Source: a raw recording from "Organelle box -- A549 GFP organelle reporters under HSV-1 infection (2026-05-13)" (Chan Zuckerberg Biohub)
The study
Live A549 human lung adenocarcinoma cells, each well carrying one GFP-tagged organelle marker, are filmed uninfected or infected with mCherry-tagged herpes simplex virus 1 (HSV-1) at MOI 3 on a spinning-disk confocal. The collection allows organelles to be compared with and without infection.

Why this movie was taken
It is one field of the uninfected control, well A2 (9 fields filmed with this marker; 16 infected fields are in well B2). Four panels show the same field. Top left: GFP-tagged GOLGA2, a Golgi marker, as the archive's maximum projection, which may not span the whole cell depth. Top right: label-free phase reconstructed from brightfield, one plane. Bottom left: the virus's mCherry channel, one plane. Bottom right: Hoechst (DNA), one plane. Eight frames, at 0, 3, 6, 9, 12, 15, 18 and 21 h after virus was added to the infected wells; no virus was added here. 0.352 µm per pixel. Fluorescence is reduced in size, at fixed contrast with gamma 0.7; the brightest parts can saturate. No bleaching, drift or focus correction was added. Cells can move, divide or detach unseen between frames. Fields of one well may overlap. The field was not chosen for what it shows and may be uneventful.

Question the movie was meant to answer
Without virus, what do the Golgi marker, cell shape, nuclei and mCherry channel look like over 21 h, and does any of them change?

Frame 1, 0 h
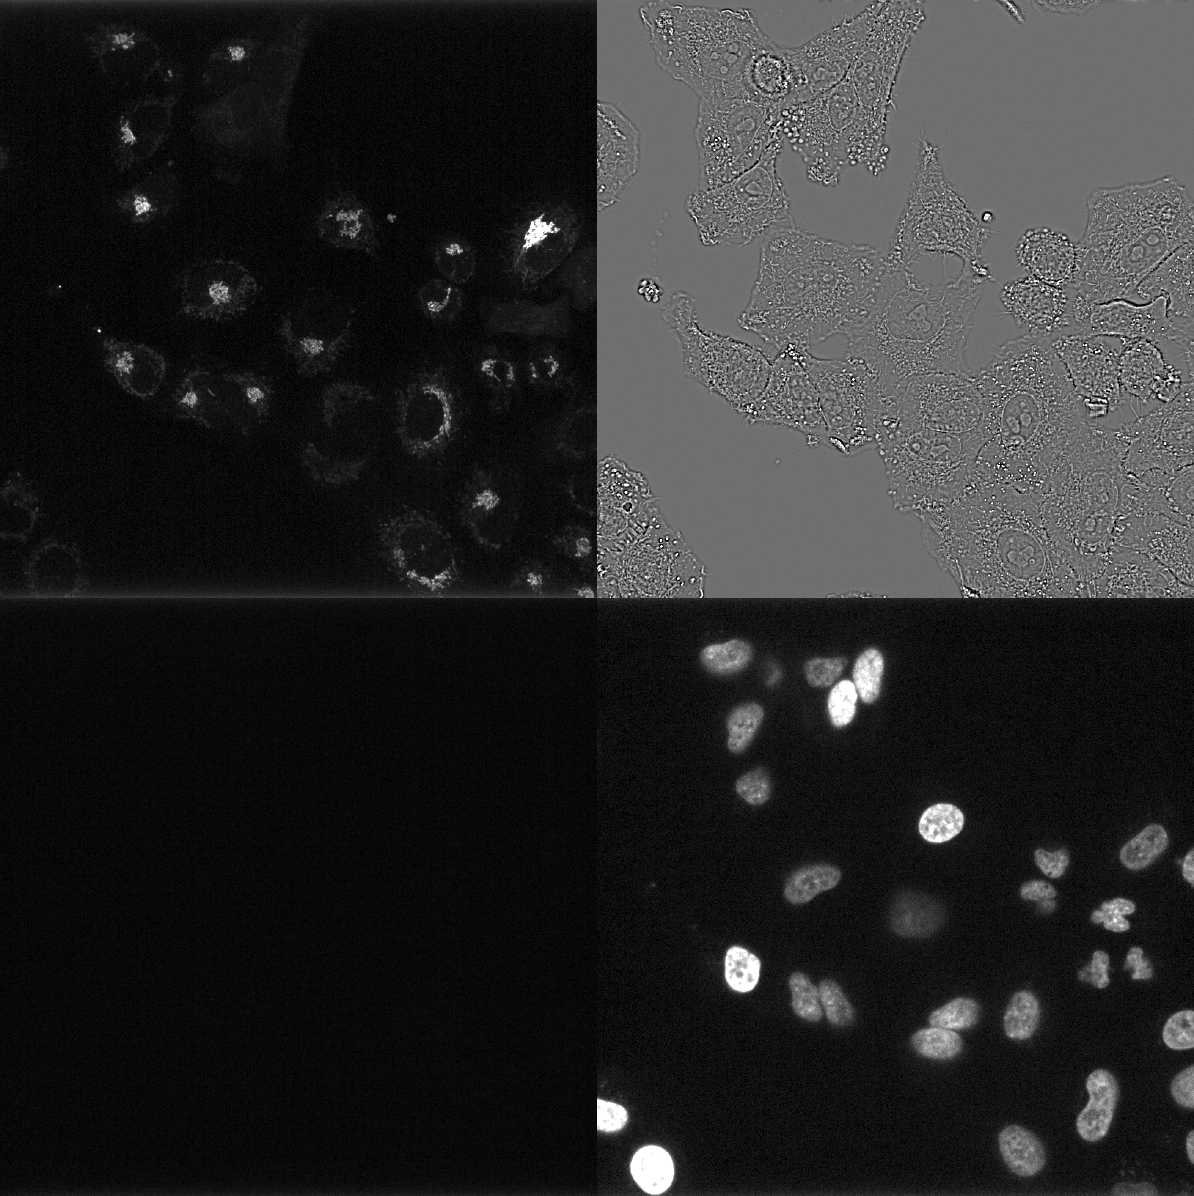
These are A549 lung carcinoma epithelial cells growing as loose islands with open substrate between them. GOLGA2 (GM130) is a cis-Golgi matrix protein that helps tether incoming vesicles and link stacks into a ribbon. In interphase, dynein-driven transport along microtubules normally gathers that ribbon beside the centrosome; at mitosis it disperses, then reassembles in each daughter. HSV-1 is known from other work to fragment the Golgi, so this uninfected well shows how much Golgi shape varies without virus.

At the start most cells are spread and in interphase, with oval nuclei and a compact GOLGA2 cluster on one side of the nucleus. A few large cells instead carry the marker as a ring or scattered patches around the nucleus, so a dispersed Golgi is not by itself a sign of infection. Marker level also differs widely, and some cells show only a faint diffuse signal, probably from uneven expression.

Toward one side of the large island, small cells sit in pairs, some still rounded, with small lobed nuclei and small Golgi clusters or arcs. They are probably daughters that recently divided, although lobed nuclei alone cannot prove it. The mCherry channel is dark, as expected without virus.

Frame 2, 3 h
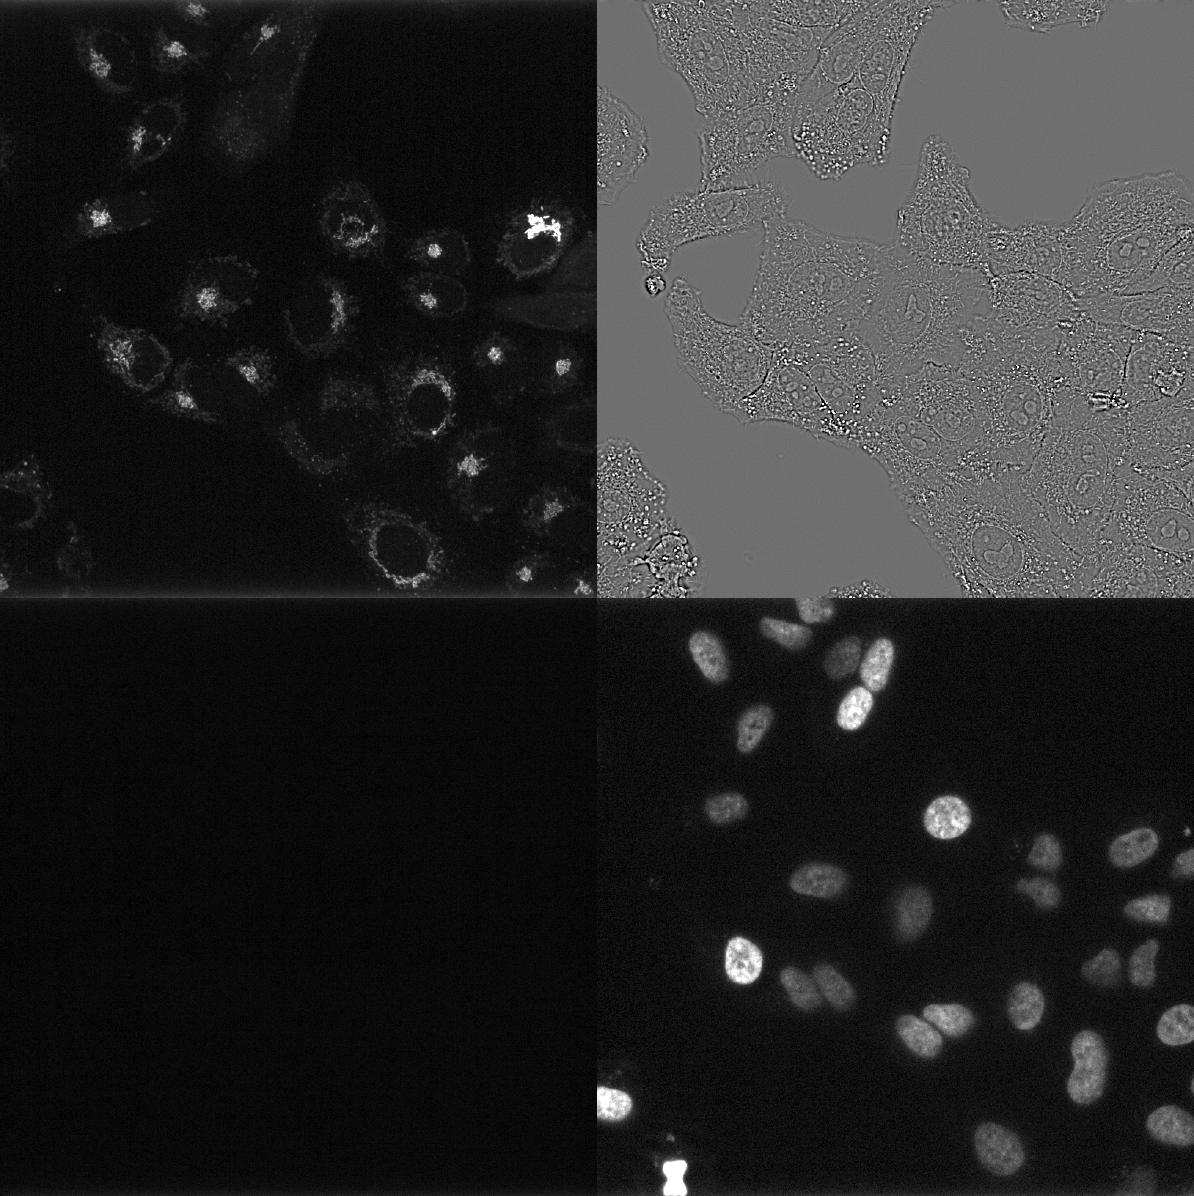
The young cell pairs are settling into interphase, which supports the earlier reading that they had recently divided. They have flattened against their neighbours, their lobed nuclei have become larger and smoother, and their small GOLGA2 arcs have gathered into single compact clusters. Chromatin is probably decondensing as dynein draws Golgi elements to each centrosome.

At the edge of the lower island, a cell that had a bright round nucleus with GOLGA2 around it is now rounded, with very bright, dumbbell-shaped chromatin. Its marker has become faint and scattered. This is most likely anaphase with a mitotically disassembled Golgi; apoptotic condensation is less likely but not excluded by one frame.

A border cell has stretched into open substrate with its Golgi ahead of the nucleus, in the direction of extension, as in many polarised migrating cells. The large cells keep their perinuclear rings, so that layout persists for at least 3 h without virus. The mCherry channel stays dark.

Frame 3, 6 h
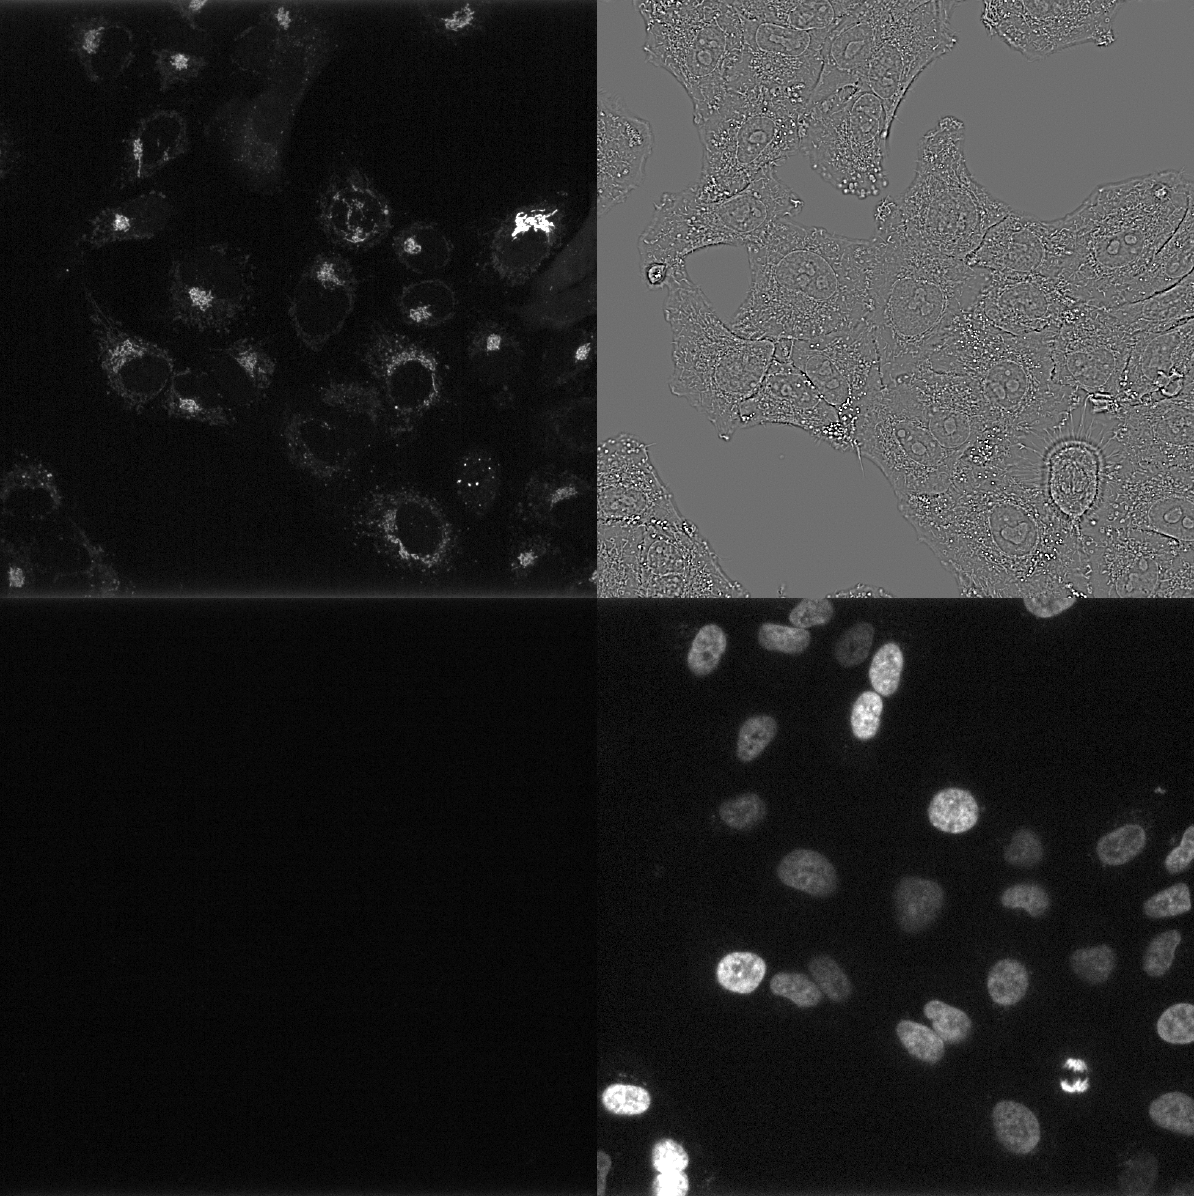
A second cell, in the large island, has entered mitosis and dismantled its Golgi. At 3 h it was flat, with a large bean-shaped nucleus and one compact GOLGA2 cluster. Now it has rounded up, held by radiating retraction fibres, and its chromatin forms two separating sets, so it is in anaphase. GOLGA2 has become a few bright puncta in a faint haze. In other cells, mitotic CDK1 phosphorylates GM130 and releases the vesicle tether p115, helping the stacks disperse (PMC9263219).

The earlier dividing cell in the lower island now has two bright, touching nuclei in flattened cytoplasm. This supports anaphase and argues against apoptosis. GOLGA2 there is weak and patchy, but it was also only a faint ring around the nucleus before mitosis, so weak marker alone does not show that Golgi reassembly is incomplete.

Interphase Golgi also remodels: one elongated cluster has gathered at one end of its nucleus, while the cell with the bright round nucleus has GOLGA2 strands spread more widely over it. Border cells keep moving, narrowing gaps between them. The mCherry channel remains dark.

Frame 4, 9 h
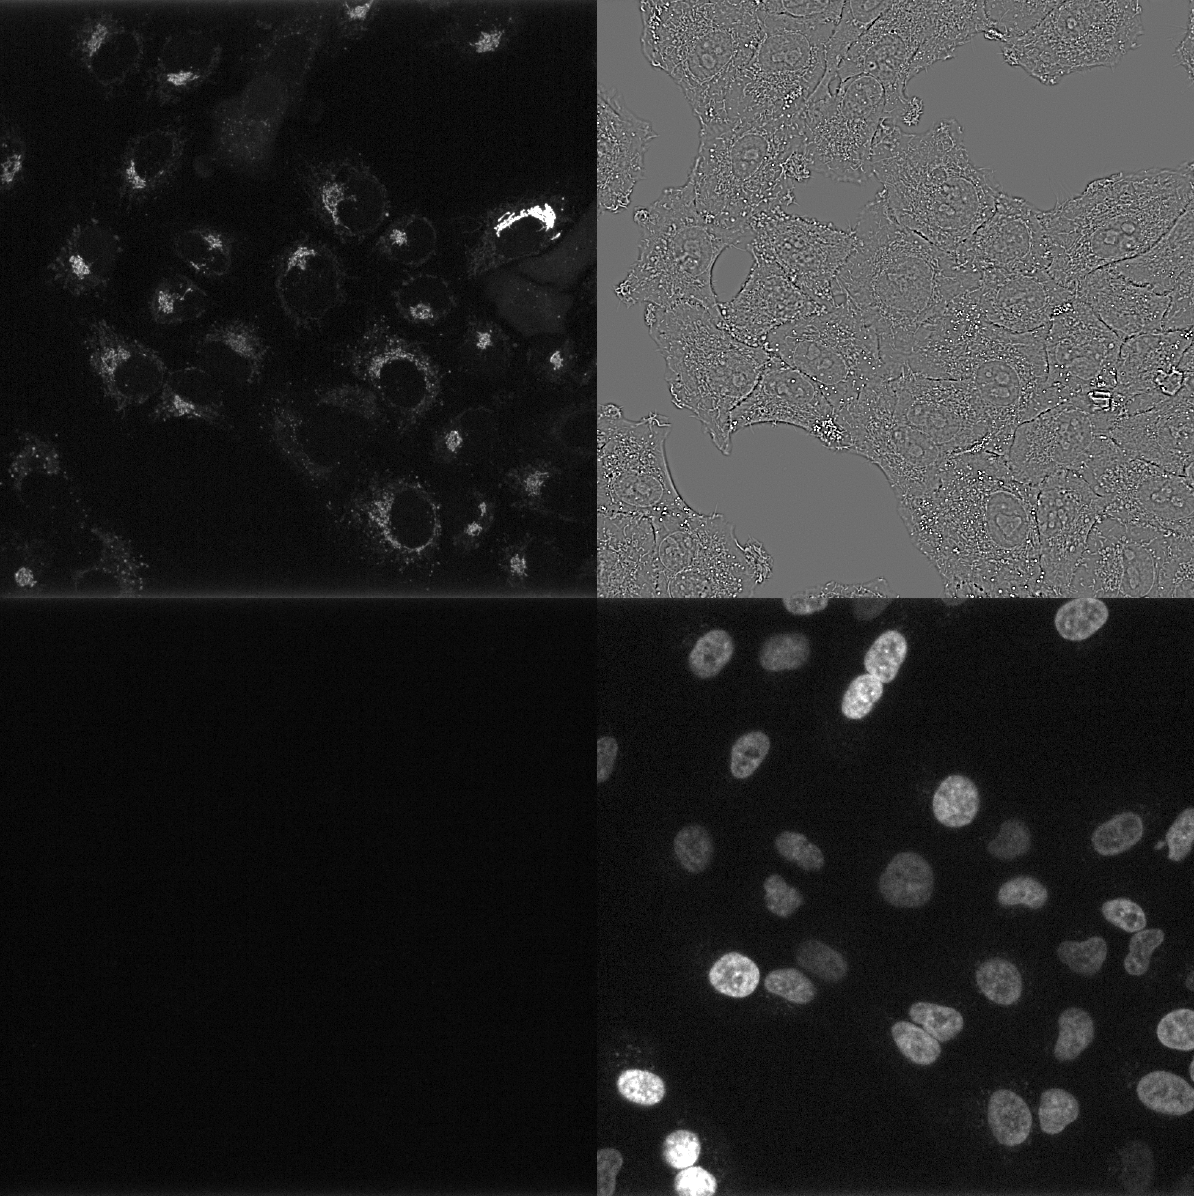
The cell that was in anaphase at 6 h has finished dividing, and both daughters have rebuilt a Golgi within 3 h. They have flattened into the large island, each with a smooth interphase nucleus and a small GOLGA2 cluster where there had been scattered puncta. Phosphatases probably reversed the mitotic phosphorylation, letting stacks tether again and gather at each centrosome.

Another cell apparently divided wholly between frames. Near the small gap in the large island, one cell with a large nucleus and compact Golgi has been replaced by two small cells with lobed nuclei, each with its own cluster.

Golgi dispersal outside mitosis is also reversible: the cell with the bright round nucleus has drawn its spread GOLGA2 strands mainly to one side. The large perinuclear rings persist, and the touching nuclei in the lower island still have only weak, scattered marker around them, perhaps from low expression rather than slow reassembly. Island edges continue to advance, shrinking the gap. The mCherry channel stays dark.

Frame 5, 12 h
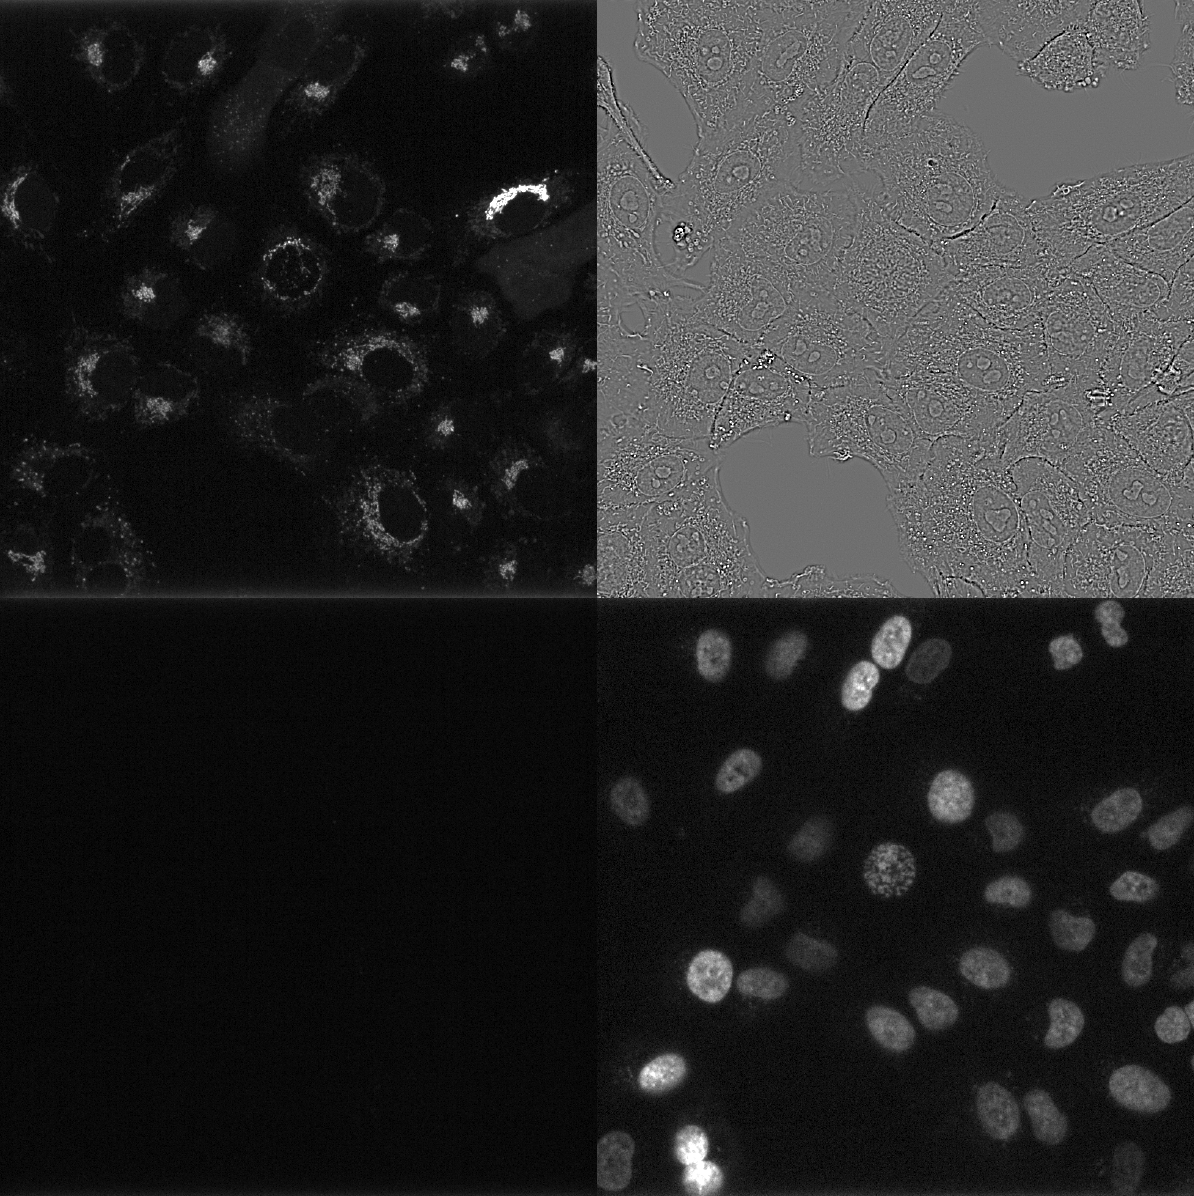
A cell near the middle of the large island is entering mitosis, and its Golgi is being taken apart before the cell rounds up. Its large, evenly stained nucleus has resolved into fine condensed threads, typical of prophase, while its one-sided GOLGA2 cluster has spread into a punctate ring around the nucleus. The cell is still flat, so ribbon breakup precedes the full dispersal seen in the earlier anaphase cell. In other cells, ribbon unlinking begins in G2 and is needed for mitotic entry (PMC9263219). Unlike the marker around the nuclei of the large cells, this ring accompanies chromatin condensation.

Two other cells seem to have divided between frames. At the upper island edge, one cell has been replaced by two with small, lobed nuclei and separate Golgi clusters. At the far edge of the large island, a large nucleus with only faint GOLGA2 has probably given two smaller ones with a cell border between them. The touching nuclei in the lower island still have scattered GOLGA2, making slow reassembly alone less likely.

Spreading cells have closed the small gap inside the large island, and the larger lower gap is shrinking. The mCherry channel remains dark.

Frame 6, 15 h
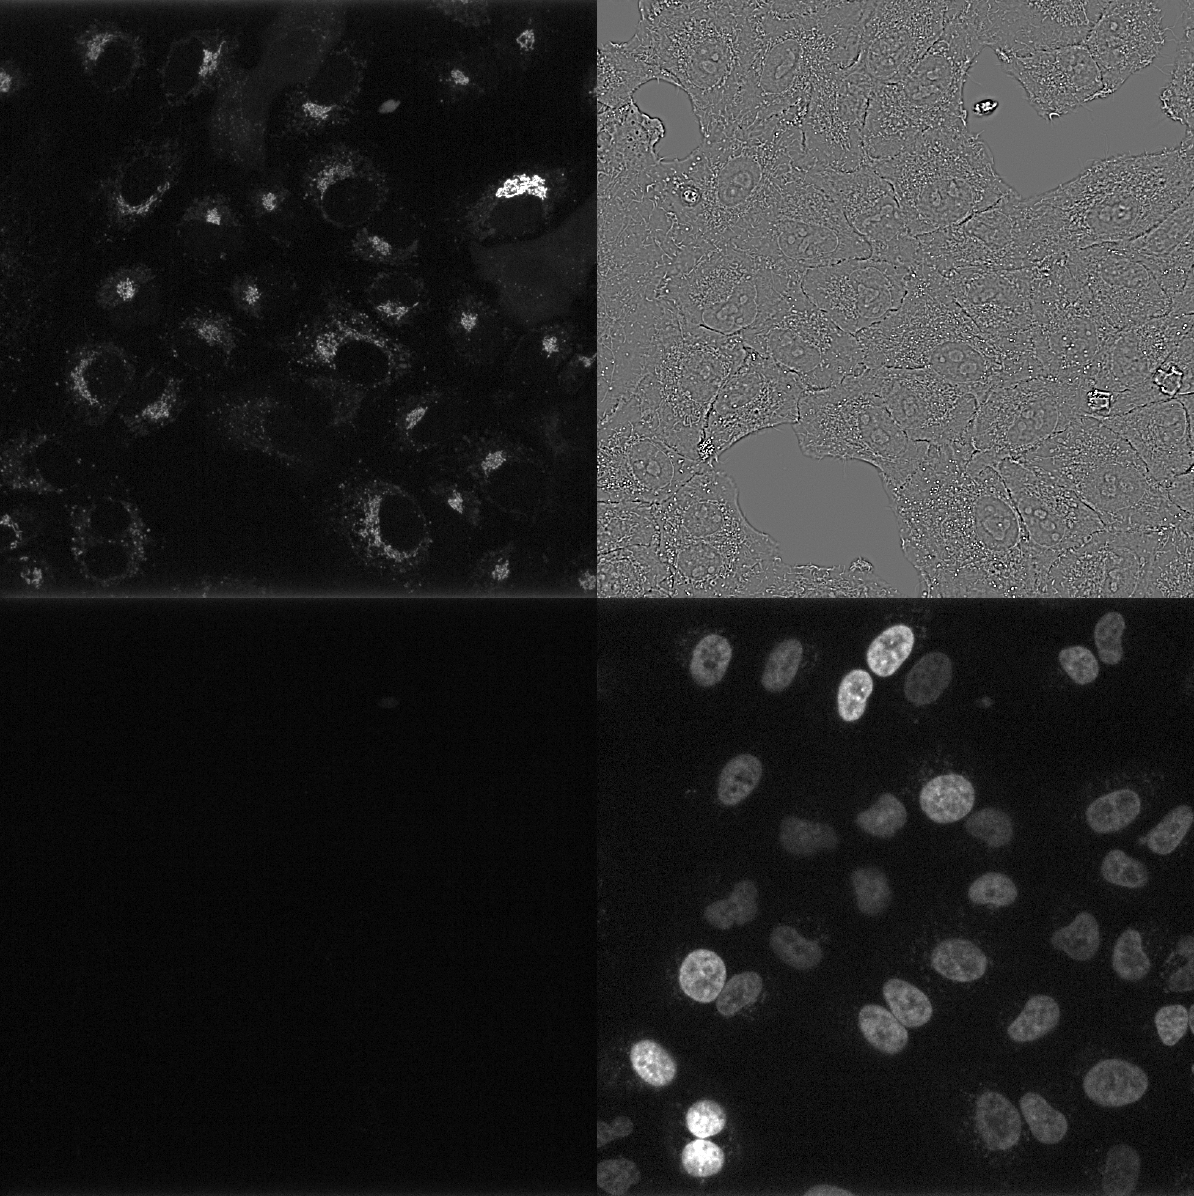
The cell caught in prophase at 12 h has finished mitosis, so everything from prophase to Golgi reassembly fits within one 3 h interval. Two smooth, flattened nuclei lie where it stood, each with its own compact GOLGA2 cluster in place of the punctate ring. This confirms that its ring was mitotic unlinking. The upper-edge daughters have also spread, with larger, smoother nuclei. Another cell, at the outer edge of the lower island, has apparently divided unseen: one large nucleus with a strand-like Golgi has given way to two small, lobed nuclei, each with GOLGA2 fragments beside it and a cell border between them.

Elsewhere in the lower island, the two bright nuclei now sit together inside what looks like one shared ring of GOLGA2 puncta, with no clear border between them. They probably belong to one binucleate cell whose cytokinesis failed, though a faint boundary could be missed.

The brightest Golgi has contracted from an arc around its nucleus to a cap on one side, more interphase remodelling. Cells have closed in on the upper gaps. A detached body there glows faintly in the mCherry, GFP and Hoechst channels alike, so it is probably autofluorescent dead material, not virus; the attached cells remain dark in mCherry.

